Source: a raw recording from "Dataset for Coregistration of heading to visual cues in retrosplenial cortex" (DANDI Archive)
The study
The authors ask how retrosplenial cortex aligns the sense of heading with visual landmarks. Awake head-fixed mice stand in an air-floated circular chamber with cues on its wall. A motor turns the chamber and the mouse walks with the floor, so its heading relative to the cues changes while its head stays still.

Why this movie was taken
It is one of many recordings collected under different cue and lighting conditions; here identical cues are on opposite walls. Whether the lights were on is not recorded. The single panel shows two-photon fluorescence (920 nm excitation) from excitatory cell bodies and neuropil in female mouse SKKS089 (TITL-GCaMP6s, Slc17a7-Cre). GCaMP6s brightens when a neuron fires. The clip covers 0 to 53.7 s in 180 frames, about 0.3 s apart. The chamber is still until 3.8 s (heading about -154 degrees), then turns at about 20 degrees/s from 3.9 s to the end, returning to the starting heading at 22.4 and 40.8 s. Pixels are 1.82 µm (field about 690 µm). Each frame averages three raw frames, with 2x2 binning, slight smoothing and fixed contrast, so brief events are blurred. Motion and bleaching are uncorrected; orientation may be rotated or mirrored. It is an excerpt not chosen for its content and may be uneventful.

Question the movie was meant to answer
Does the activity of individual neurons vary with the mouse's heading relative to the two identical cues, and if so, how?

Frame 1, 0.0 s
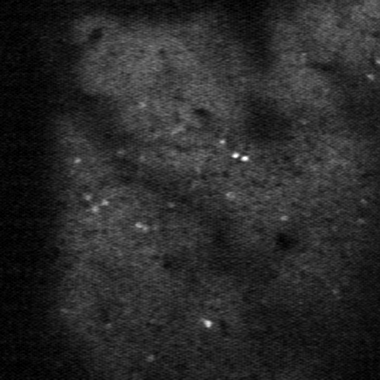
The tissue is retrosplenial cortex of an awake mouse, where excitatory neurons combine an internal sense of heading, supplied largely by the thalamic head-direction system, with visual input about landmarks. In other work, some retrosplenial cells fire over one range of headings, while others respond to a cue wherever it appears. Identical cues on opposite walls pull these apart: a neuron driven by cue appearance should fire at two headings about 180 degrees apart, whereas one following an unambiguous heading signal should fire once per turn. If the lights are off, cue vision cannot contribute.

Calcium entering during spikes binds GCaMP6s, which brightens within a few hundred milliseconds and fades over a second or more, so activity will trail heading somewhat once rotation begins.

Now the chamber is still, with heading fixed near -154 degrees, and activity looks sparse. Only a scatter of soma-sized spots, about 10-15 µm across, stand out from diffuse neuropil, the brightest being an adjacent pair near the centre of the field and one isolated cell far from them. These may be firing or may simply have high resting fluorescence; one frame cannot tell. Dark bands crossing the neuropil are probably shadows of overlying blood vessels, which absorb light, rather than silent tissue.

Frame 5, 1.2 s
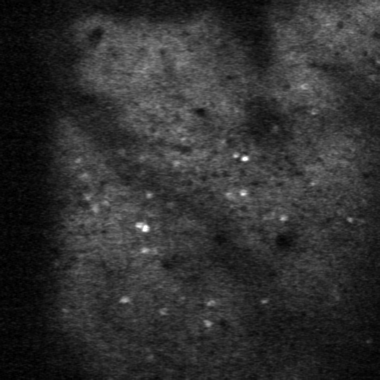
Different neurons are taking over the activity although the chamber is still, so a change in heading cannot be the cause. In the close-set pair left of centre, one cell brightens stepwise from 0.3 to 1.2 s to become among the brightest in the field. Several previously dim cells join it, including one beneath the central pair from about 0.6 s and a few scattered below. Such a climb suggests repeated spiking, with calcium building up faster than it is cleared.

Meanwhile the isolated bright cell and one member of the central pair fade over about a second, as expected for GCaMP6s after firing slows. Those two were therefore probably active at the start, whereas the other member of the central pair stays bright and remains ambiguous.

Walking, arousal or internally generated activity could drive this turnover. A slight focal shift could contribute, since unlabelled dark spots also look sharper. Either way, heading tuning must be judged against this stationary variability.

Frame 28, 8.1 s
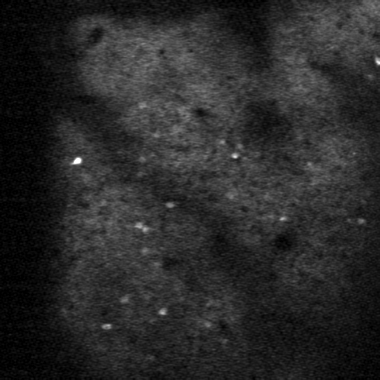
The active set of neurons turns over again as the chamber starts turning at 3.9 s, now about 80 degrees past its starting heading. Within about a second of onset several cells rise together: a previously dim cell at the far left edge, two at the right edge, the left member of the central pair and the isolated cell that was bright at 0.0 s. The left-edge cell stays bright to 8.1 s, so it probably keeps firing. The right-edge cells peak by about 5 s and then decay. A thin process running into the upper one lights up with its cell body, so it is probably a dendrite filling with calcium. Neuropil peaks at about 4.5 s, suggesting shared input.

The head itself stays still, so the vestibular drive that dominates retrosplenial angular-velocity signals in passively rotated mice (PMC8823706) is absent; walking, arousal or visual motion could act instead.

The other central cell fades as its neighbour peaks near 5.7 s, so it was firing rather than merely bright at rest. The left-of-centre pair declines overall. Yet one lower cell flares at 3.6 s, before rotation.

A heading-tuned edge cell should recur around 23 s; a cue-driven one also around 14 s.

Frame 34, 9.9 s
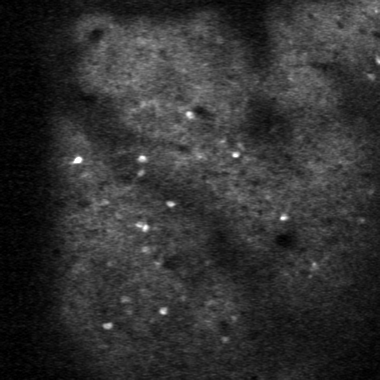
Several neurons fire together about 120 degrees into the turn, joining cells that had built up more gradually. Between 9.6 and 9.9 s, one cell beside the small dark spot above centre and another along the left vessel shadow go from barely visible to among the brightest, which suggests a burst of spikes. Just below the second, a neighbour had already climbed from 8.7 to 9.3 s and then dimmed slightly. The cell right of centre also rose early, around 9.0 s, so the population is not simply switching on as one.

In the left-of-centre pair, one member recovers from about 9.3 s and overtakes its partner. A lower-left cell fades, then rebounds at 9.9 s. This shared jump could reflect common input from heading, a cue or arousal, but a small focus shift may contribute because dark details change too.

The left-edge cell has stayed bright across roughly 100 degrees, so any heading tuning would be broad; sustained drive from movement is equally possible. Recurrence of the new burst near 28 s would favour heading, and near 19 s as well, cue appearance.

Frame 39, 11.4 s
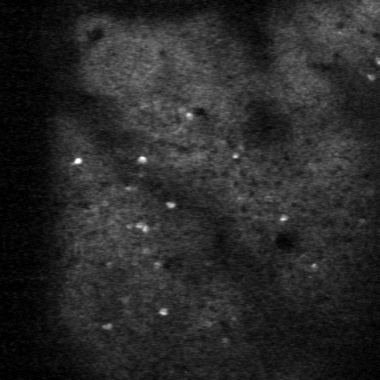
The burst is breaking up into different time courses as the chamber reaches nearly 150 degrees of rotation. The two neurons that jumped together at 9.9 s now diverge: the one along the left vessel shadow stays bright, probably because it keeps spiking, while the one beside the dark spot fades by 11.4 s. The vessel cell's lower neighbour dims almost into the neuropil, and the central cell also declines, as expected when calcium clears after firing slows. These separate fates make a focus shift alone an unlikely explanation for the earlier burst.

Two faint spots emerge from about 10.8 s, one below the vessel-shadow cells and one beside the left-of-centre pair, so recruitment continues weakly as other cells drop out. Several cells dip together at 10.5 s and recover by 10.8 s, too briefly and too uniformly for a secure neural reading; tissue movement probably contributes.

The left-edge cell remains bright across about 130 degrees, making narrow heading tuning still less likely.

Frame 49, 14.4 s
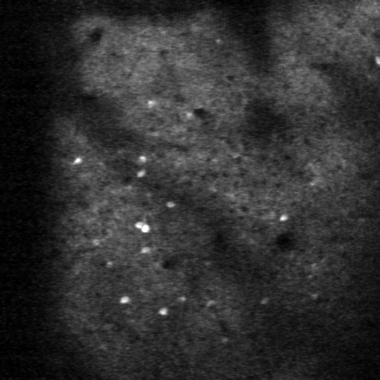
The active ensemble changes again as the chamber passes half a turn, reaching about 205 degrees of rotation. A lower-left neuron rises out of the neuropil from 12.9 s and keeps climbing, while the left-of-centre pair strengthens mainly after 13.5 s, its lower member becoming one of the brightest cells; both probably reflect accelerating spiking. A previously dim cell above them joins at 13.8 s, and the cell right of centre strengthens too. Meanwhile the cell at the far lower left keeps fading.

Along the left vessel shadow the upper neighbour dims to 13.5 s as the lower recovers, although they lie only about 25 µm apart, so neighbouring cells probably receive different drive; by 14.4 s the upper is rising again.

The pair was also active near the starting heading, which could fit a response repeating every half turn, but its rebound near 9.9 s complicates that. The left-edge cell weakens by about 40% to 13.8 s and then begins to rebound, and the upper right-edge cell also rises from 13.8 s. Both had switched on near 10 degrees of rotation, so this is a first hint of a half-turn repeat, although shared input would recruit them together as well.

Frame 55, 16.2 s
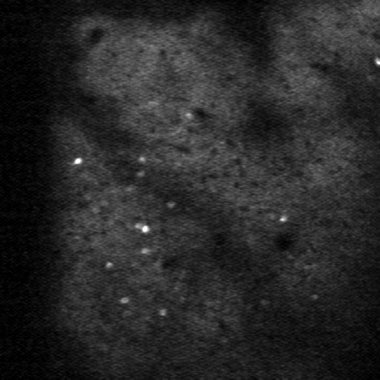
Much of the active ensemble is winding down as rotation reaches about 240 degrees. The cell that joined above the pair at 13.8 s fades to near neuropil level by about 15.6 s, while the vessel-shadow neighbours and lower-left neuron, after a last rise at about 14.7 s, fade more slowly, as expected when calcium clears after firing slows. The neuropil dims too, consistent with weaker shared input.

The right-edge cell follows the same course: it peaks at 14.7 s and decays, and the thin process running into it is visible only around that peak, as at rotation onset. This fits spikes invading a dendrite, whose calcium falls back into the background sooner than the soma's.

Several neurons depart from the decline. The pair's lower member stays bright while its partner drops, suggesting continued spiking. A small cell below and left of them switches on at about 14.7 s and holds. The cell beside the dark spot brightens at 14.7 s, then weakens by 16.2 s; this comes only about 95 degrees after its 9.9 s burst, which fits neither one preferred heading nor a simple half-turn repeat. The left-edge cell regains its full brightness by 14.7 s and keeps it.

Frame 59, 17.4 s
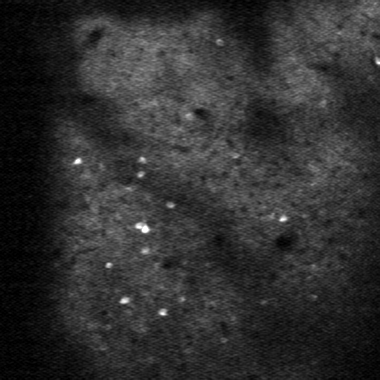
The decline seen by 16.2 s reverses in part of the population as rotation nears 265 degrees. Two neighbouring cells well below the left-of-centre pair brighten from about 16.5 s and keep most of that gain, and the pair's upper member regains signal over the same period. This stepwise build-up probably reflects renewed spiking.

A more abrupt change follows at 17.4 s, when the lower vessel-shadow cell, the cell above and right of the pair and several others brighten together, and a ring-shaped soma emerges beside the vessel shadow at the top of the tissue. The ring fits GCaMP6s filling the cytoplasm but not the nucleus. The neuropil brightens by about 14% in the same frame, almost uniformly, so shared input or a movement-related change in overall brightness adds to the jump; but the cell above and right of the pair more than doubles, which a common change cannot explain. The cell beside the dark spot rises only slightly.

The pair's upper member has now risen near 120, 205 and 265 degrees, which favours neither a single preferred heading nor a clean half-turn repeat. The left-edge cell persists.

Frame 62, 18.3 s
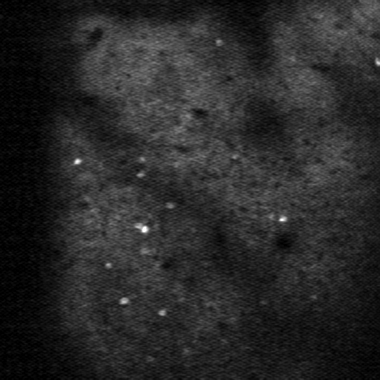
Most of the cells that brightened together at 17.4 s now lose signal as rotation reaches about 280 degrees, without another group replacing them. Both vessel-shadow neighbours, the cell above and right of the pair, and the two cells well below it dim over 0.9 s, as expected if firing slows and GCaMP6s unbinds calcium. The pair's upper member also fades, so its latest rise was brief, while its partner stays bright and probably keeps spiking.

The decline is not only in single cells. The neuropil dims by nearly a fifth, almost uniformly across the tissue, so withdrawal of shared input or a movement-related change in overall brightness accounts for part of it. The cell at the top of the tissue, which rose at 17.4 s, keeps most of its signal, so the losses are not uniform.

The vessel-shadow cells are falling as the chamber nears 300 degrees, half a turn after their 9.9 s activity. A cue-driven repeat would require a rebound around 19 s, and none has begun. The left-edge cell persists across about 260 degrees.

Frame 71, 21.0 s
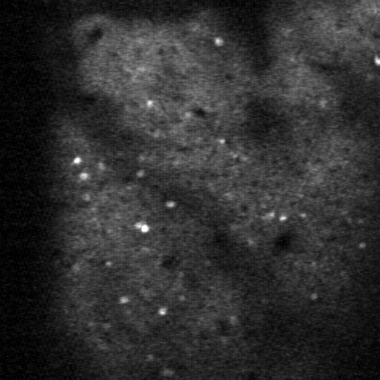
A new group of neurons joins the active ensemble as rotation nears 335 degrees, after about two seconds of mostly weak, local changes. Between 20.4 and 21.0 s, cells flare in the upper tissue, just below the left-edge cell and near the top. This fast onset fits bursts of spikes, perhaps driven by shared heading, movement or arousal input. The tissue also shifts sideways by about 2 µm, so a small change of focus may contribute. However, a small cell further below the left-edge cell, which switched on at 18.9 s, fades as the others brighten, so the change is not uniform.

The upper vessel-shadow cell recovers briefly at 18.6 s to about half its 9.9 s level, then sinks back, while its lower neighbour stays moderately bright without a fresh burst. Neither clearly repeats its earlier strong activity half a turn later, which weighs against simple cue-driven firing. The cell beside the dark spot brightens only modestly near 18.9 s. Recurrence of the new group near 39.5 s would favour heading; near 30 s as well, cue appearance.

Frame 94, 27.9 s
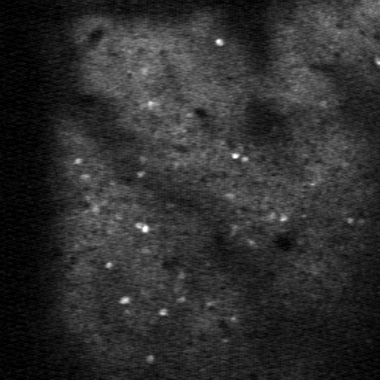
Retrosplenial neurons undergo their largest joint recruitment so far just before the chamber completes its first turn, then disperse as it reaches about 105 degrees into the second. Between 21.0 and 22.2 s the cell above the central pair, a small lower-left cell, the upper vessel-shadow cell and one central member switch on to near their strongest, and the right-edge cell's dendrite lights up with its soma. Most then fade over a few seconds as calcium clears. The vessel cell's second burst comes about 230 degrees after its first, fitting neither one preferred heading nor a half-turn repeat.

The central pair gives a hint of heading linkage: by 24.6 s activity has passed from one member to the other, as it did near 5 s, within about 20 degrees of the same heading. But the second member peaks again at 27.6 s.

The left-edge cell dims from 23 s and is at half strength by 25.5 s, at headings where it was bright last turn. That argues against fixed heading tuning, and rotation alone does not sustain it; walking or arousal may have changed.

By 27.9 s the upper-tissue and top cells have brightened together, only about 135 degrees after their 21.0 s flare, suggesting shared input rather than a half-turn repeat. The upper vessel cell's full-turn test is due at about 28.4 s.

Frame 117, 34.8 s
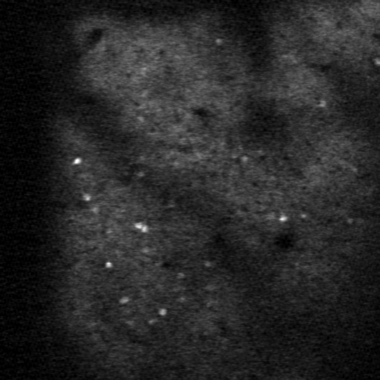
The ensemble winds down, then is recruited again and collapses, as the chamber goes from about 105 to 240 degrees into its second turn. The top and upper-tissue cells fade by 30.3 s and the left member of the central pair by about 31.5 s, as calcium clears, while the right member holds a low, steady signal. The upper vessel-shadow cell fails its full-turn test, staying weak from 28 to 29 s.

The left-edge cell reignites within 0.3 s at 30.6 s and stays bright. Its quiet spell covered headings where it was active last turn, so a slow internal or behavioural state probably gates it more than heading does. The right-edge cell, which had risen half a turn apart in the first turn, shows no rise at about 33 s, so that hint does not repeat.

Around 33.3 to 33.9 s many neurons and the neuropil brighten together, including a crescent-shaped soma in the upper tissue, then most dim by 34.8 s. Shared input or arousal could cause this, though a field-wide brightness change contributes.

The cell below and left of the left-of-centre pair jumps between 33.3 and 33.9 s and then begins to fade. This is roughly one turn after its activity near 15.6 s, but its strongest burst was near 21.6 s. The pair itself reverses: now the upper member outlasts the lower.

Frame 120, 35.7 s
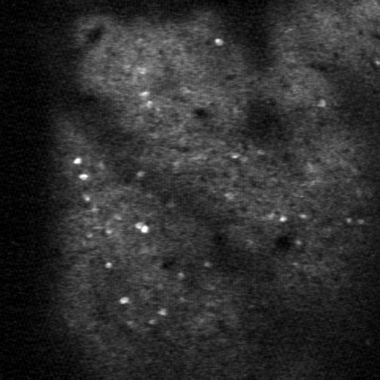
The retrosplenial ensemble is recruited again about a second after its collapse, with the chamber near 260 degrees of its second turn. The cell just below the left-edge neuron goes from nearly invisible to among the brightest between 35.1 and 35.7 s, while the top cell and two close neighbours in the upper tissue climb alongside it. This stepwise rise fits calcium accumulating during bursts of spikes.

These sites largely match the 21.0 s flare, but they return about 290 degrees later, ahead of the full-turn test at 39.5 s. The top and upper-tissue cells also brightened at 27.9 s, so a single narrow heading field looks unlikely; recurring shared input or arousal probably contributes.

One turn after the 17.4 s joint jump, a lower-left cell strengthens too, a weak hint of heading linkage. The left-of-centre pair reverses again, its lower member overtaking the upper. The cell right of centre loses about a fifth of its signal while the neuropil brightens by about a fifth, so this is not simply a change in overall brightness.

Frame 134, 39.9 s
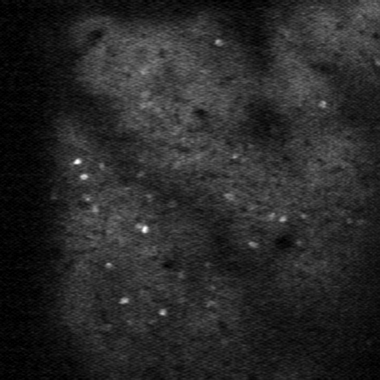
The upper-tissue group has not repeated on its full-turn schedule. Its two close neighbours stay active, on and off, until 38.4 s, then sink towards the neuropil by 39.3 to 39.9 s, when a heading-tuned repeat of the 21.0 s flare should be rising. The top cell also dims. This favours shared input or behavioural state over one narrow preferred heading, now that the chamber is near 340 degrees of its second turn.

Other neurons follow their own courses. A cell just right of the left-edge neuron is bright from about 36.9 to 38.1 s, then fades, a brief probable burst. A cell left of the large dark spot emerges by 38.4 s and persists as others fall, so the decline is not uniform. The left-edge cell stays bright.

In the left-of-centre pair the lower member outlasts the upper, as it did about a turn earlier near 18.3 s, a modest heading hint given their many reversals. Many cells dip together at 36.3 and around 37.5 to 37.8 s but recover within a second, together with the whole neuropil, so tissue movement or another field-wide change probably adds to those swings.

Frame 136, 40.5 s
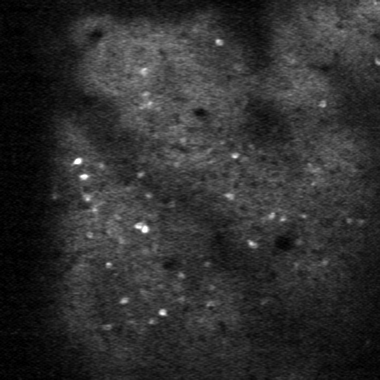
The retrosplenial ensemble is recruited again as the chamber completes its second turn, about 5 degrees short of the starting heading. The upper member of the left-of-centre pair climbs to rejoin its partner, while the left-edge cell, its lower neighbour and the left member of the central pair strengthen. This fits renewed spiking on top of calcium that has not fully cleared. The neuropil brightens by about a fifth at the same time, so shared input or a movement-related brightness change adds to the rise; but the left central member more than doubles and its partner stays weak, so the cells differ in drive.

At this heading one turn earlier, near 22.2 s, the cell above the central pair, the right central member, the upper vessel-shadow cell and the small lower-left cell were all near their strongest. Now the first three are weak and the fourth has only about a third of its former signal. That is strong evidence against heading alone having recruited them.

The upper-tissue sites partly re-emerge, roughly 20 degrees late and at about half their 21.0 s strength, and their other activations still argue against one narrow preferred heading.

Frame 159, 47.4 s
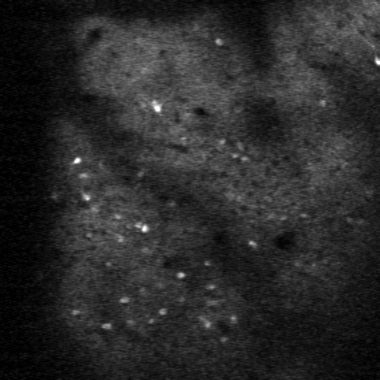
Activity moves to different neurons as the chamber goes from its starting heading to nearly 130 degrees into a third turn. The re-emerging upper-tissue cells strengthen until 41.7 s, then fade by 43.8 s, as expected when calcium clears. A soma just beside them, toward the small dark spot, brightens from 44.1 s and keeps building to about 47 s, while the cell below the left-edge neuron loses half its signal after 46.2 s. Such opposite courses suggest separate spiking in each cell.

Lower-tissue neurons join too: one peaks at 46.2 s, and below it the site that was the bright isolated cell at 0.0 s, quiet for most of the movie, lights up again from 46.5 s with a short process attached. It had also risen at rotation onset, so its firing follows no single heading. The left-of-centre pair weakens near the end, and the left-edge cell persists.

The broad brightening at 46.2 s comes about one turn after that at 27.9 s and two after 9.9 s, a hint of heading linkage, though similar jumps occurred elsewhere and overall neuropil brightness does not repeat reliably from turn to turn. The right-edge cell switches on again by 46.5 s, and its dendrite reappears with it.

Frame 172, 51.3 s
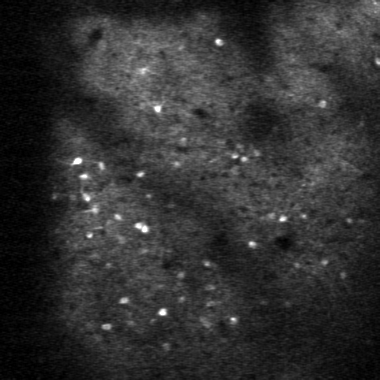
The active ensemble changes cell by cell, then many neurons brighten together as rotation goes from about 130 to 205 degrees into the third turn. The dip in the left-of-centre pair reverses at once: its upper member climbs from 47.7 s and both stay bright, probably through renewed spiking. A lower-tissue cell rises sharply by 48.9 s and holds, while the neuron above it, already falling at 47.4 s, fades as calcium clears. The new soma beside the upper-tissue cells dims, and another with short processes strengthens above them.

From 51.0 to 51.3 s the left-edge cell and its neighbours, weakened by 50.7 s, jump together. Several gain short fine processes at the same moment, which fits spikes carrying calcium into their proximal dendrites. Shared input could recruit them; the neuropil rises by less than a tenth, far too little to account for cells that double. The right-edge cell stays weak.

The pair also strengthened near 205 degrees in the first turn, a modest heading hint. The joint jump falls close to the 33.6 s heading, but rotation-locked behaviour or movement could explain that too.

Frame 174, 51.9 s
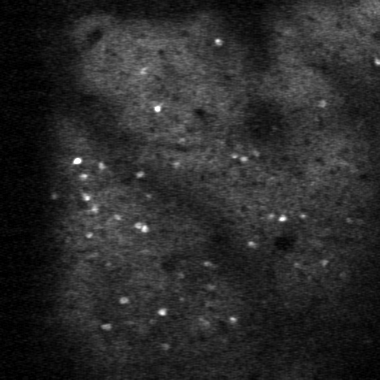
The joint recruitment at 51.3 s was brief: most of the retrosplenial cells that jumped then dim through 51.6 and 51.9 s, with rotation near 215 degrees of the third turn. The fine processes beside the left-edge cell and its lower neighbours fade within 0.6 s while their cell bodies remain. Calcium signals decay faster in dendrites than in the soma (shown in visual cortex, PMC6974354), so this fits a short burst that has ended, with calcium clearing from the thin processes first. The neuropil also dims by about 15%, so falling shared input or a movement-related brightness change adds to the loss.

The loss is uneven. The left-edge cell, the bright upper-tissue cell, the cell above the large dark spot and the second neuron below the left edge hold most of their signal, so they probably keep firing, whereas the neuron directly below the left-edge cell loses about a third. In the left-of-centre pair, the upper member drops more than the lower, as in the first turn near 240 degrees but opposite to the second.

This decline falls at almost the heading of the 33.6 s brightening, which weakens the heading link suggested for the 51.3 s jump.

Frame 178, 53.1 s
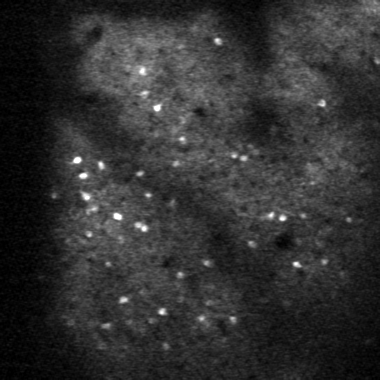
Retrosplenial neurons are recruited again in staggered fashion as rotation goes from about 215 to 240 degrees into the third turn. A neuron just above and left of the left-of-centre pair leads, jumping at 52.2 s and staying bright to 53.1 s, so it probably keeps spiking. The neuron directly below the left-edge cell also regains signal early. Most others follow at 52.8 to 53.1 s, including upper-tissue cells and one below the large dark spot. The right-edge cell fades, while the pair changes little, so this is not a uniform brightness change, although the neuropil does brighten as the late risers join.

At nearly this heading the ensemble was winding down in both earlier turns (16.2 and 34.8 s), with recruitment at about 260 to 265 degrees. A small cell above and right of the pair reaches its strongest level yet; it lies about 40 µm from the one that joined at 17.4 s, which stays weak now. So different cells are recruited near this heading, and shared input or arousal fits better than a fixed heading preference.

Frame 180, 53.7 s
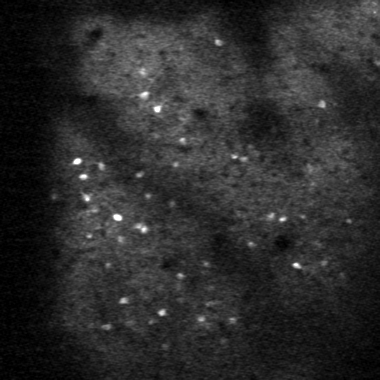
The recruitment at 53.1 s fades within about 0.6 s in most retrosplenial cells as rotation reaches about 250 degrees of the third turn. The small cell above and right of the left-of-centre pair, the neuron just right of the left-edge cell, the top cell and many lower-tissue cells lose signal, partly through calcium clearance and partly because the neuropil dims by about a tenth throughout the tissue. Faint processes show around the active upper-tissue cells near 53.4 s, probably dendrites filled by the same burst.

In the upper tissue, the middle of three cells climbs from about 52.5 s to a peak at 53.4 s and stays bright while the one above it fades and the one below holds, so their drive probably differs. The left-edge cell, its lower neighbour, the cell below the large dark spot and the neuron above and left of the pair probably keep firing.

The first two turns brought recruitment near 260 to 265 degrees, so this earlier decline weakens that heading link. Across under three turns, no cell I followed shows a clean once- or twice-per-turn response. Shared input or behavioural state may dominate, but more turns are needed to exclude tuning.

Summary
Excitatory neurons in retrosplenial cortex combine internal heading, visual and behavioural signals; spikes admit calcium, which GCaMP6s reports with a lag. Here a small, changing set of cells was active against diffuse neuropil. Turnover began before rotation: by 1.2 s some cells rose while others faded. Within about a second of rotation onset at 3.9 s several cells rose together, including the left-edge and right-edge cells. The left-edge cell then stayed bright past 22 s except for a dip at 13.8 s, faded to half by 25.5 s, and returned within 0.3 s at 30.6 s. Groups of cells brightened at 9.9, 17.4, 21.0–22.2 (the largest), 33.6, 35.7, 40.5, 46.2, 51.3 and 53.1 s, then dispersed over one to a few seconds, probably as firing slowed and calcium cleared. Within these episodes neighbours often diverged, so their drive probably differed. A process running into the right-edge cell lit up with its soma (4.8, 14.7, 21.6, 46.8 s), so it is probably its dendrite. The whole neuropil also fluctuated almost uniformly by up to about 14%, from shared input or movement, and exaggerated some joint changes; no abrupt focal jump was evident, though slow drift was present. The left-edge cell and the lower member of the left-of-centre pair reached the display ceiling in over half the frames, hiding some of their modulation.

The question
Partly, at best: individual neurons clearly vary, but the movie does not establish that heading drives this. Activity already changed at a fixed heading (0.0–1.2 s). Among 106 cell-sized sites, activity in the first turn barely predicted the second (mean correlation 0.04, no more than after arbitrary shifts), and none repeated well in all three turns. Simulated once-per-turn signals added to the same traces were recovered in 74% of sites when large but only 23% when weak, so weak tuning could be missed. In freely moving mice about 12% of retrosplenial units were head-direction cells (PMC10932540). The upper vessel-shadow cell fired at 9.9 and 21.6 s, about 230 degrees apart, and failed its full-turn test. The cell above the central pair, strong near 22 s, was almost silent at the same heading at 40.5 s. The right-edge cell rose half a turn apart in the first turn, but not in the second. Hints remain: the central pair's exchange near 5 and 24.6 s, and broad brightening at 9.9, 27.9 and 46.2 s. Fewer than three turns and unknown lighting leave tuning possible.

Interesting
1. The left-edge cell's activity lasts across most headings, with one quiet spell from about 25 to 30 s. Walking, arousal or another slow state may gate it. Vestibular drive is unlikely, because the head is still. Moderately confident that narrow heading tuning is wrong; the cause is a guess. Test by regressing its trace on running speed, pupil size and heading, including stationary periods.

2. Adjacent cells exchange dominance: the central pair between 22.2 and 24.6 s, and less securely the left-of-centre pair, whose lower member is often saturated. They may receive different inputs or inhibit each other indirectly through interneurons. Fairly confident the courses differ, unsure of mechanism. Test with neuropil-subtracted, unsaturated traces, then stimulate one cell optogenetically while imaging its neighbour.

3. More cells are active late: the share of sites above half their range rises from 8–16% in the first 42 s to 23–27% in the last 12 s. Two other clips from this mouse show no such rise, so sustained rotation alone does not explain it. The isolated bright cell of 0.0 s is not lost; its site rises at about 5 s and again at 46.5–48.5 s. Slow ensemble change or rising arousal could do this, but the tissue texture also drifts slightly, so gradual focal drift remains possible. Low confidence. Test with fast volumetric imaging, a calcium-insensitive structural marker, and equally long stationary controls.

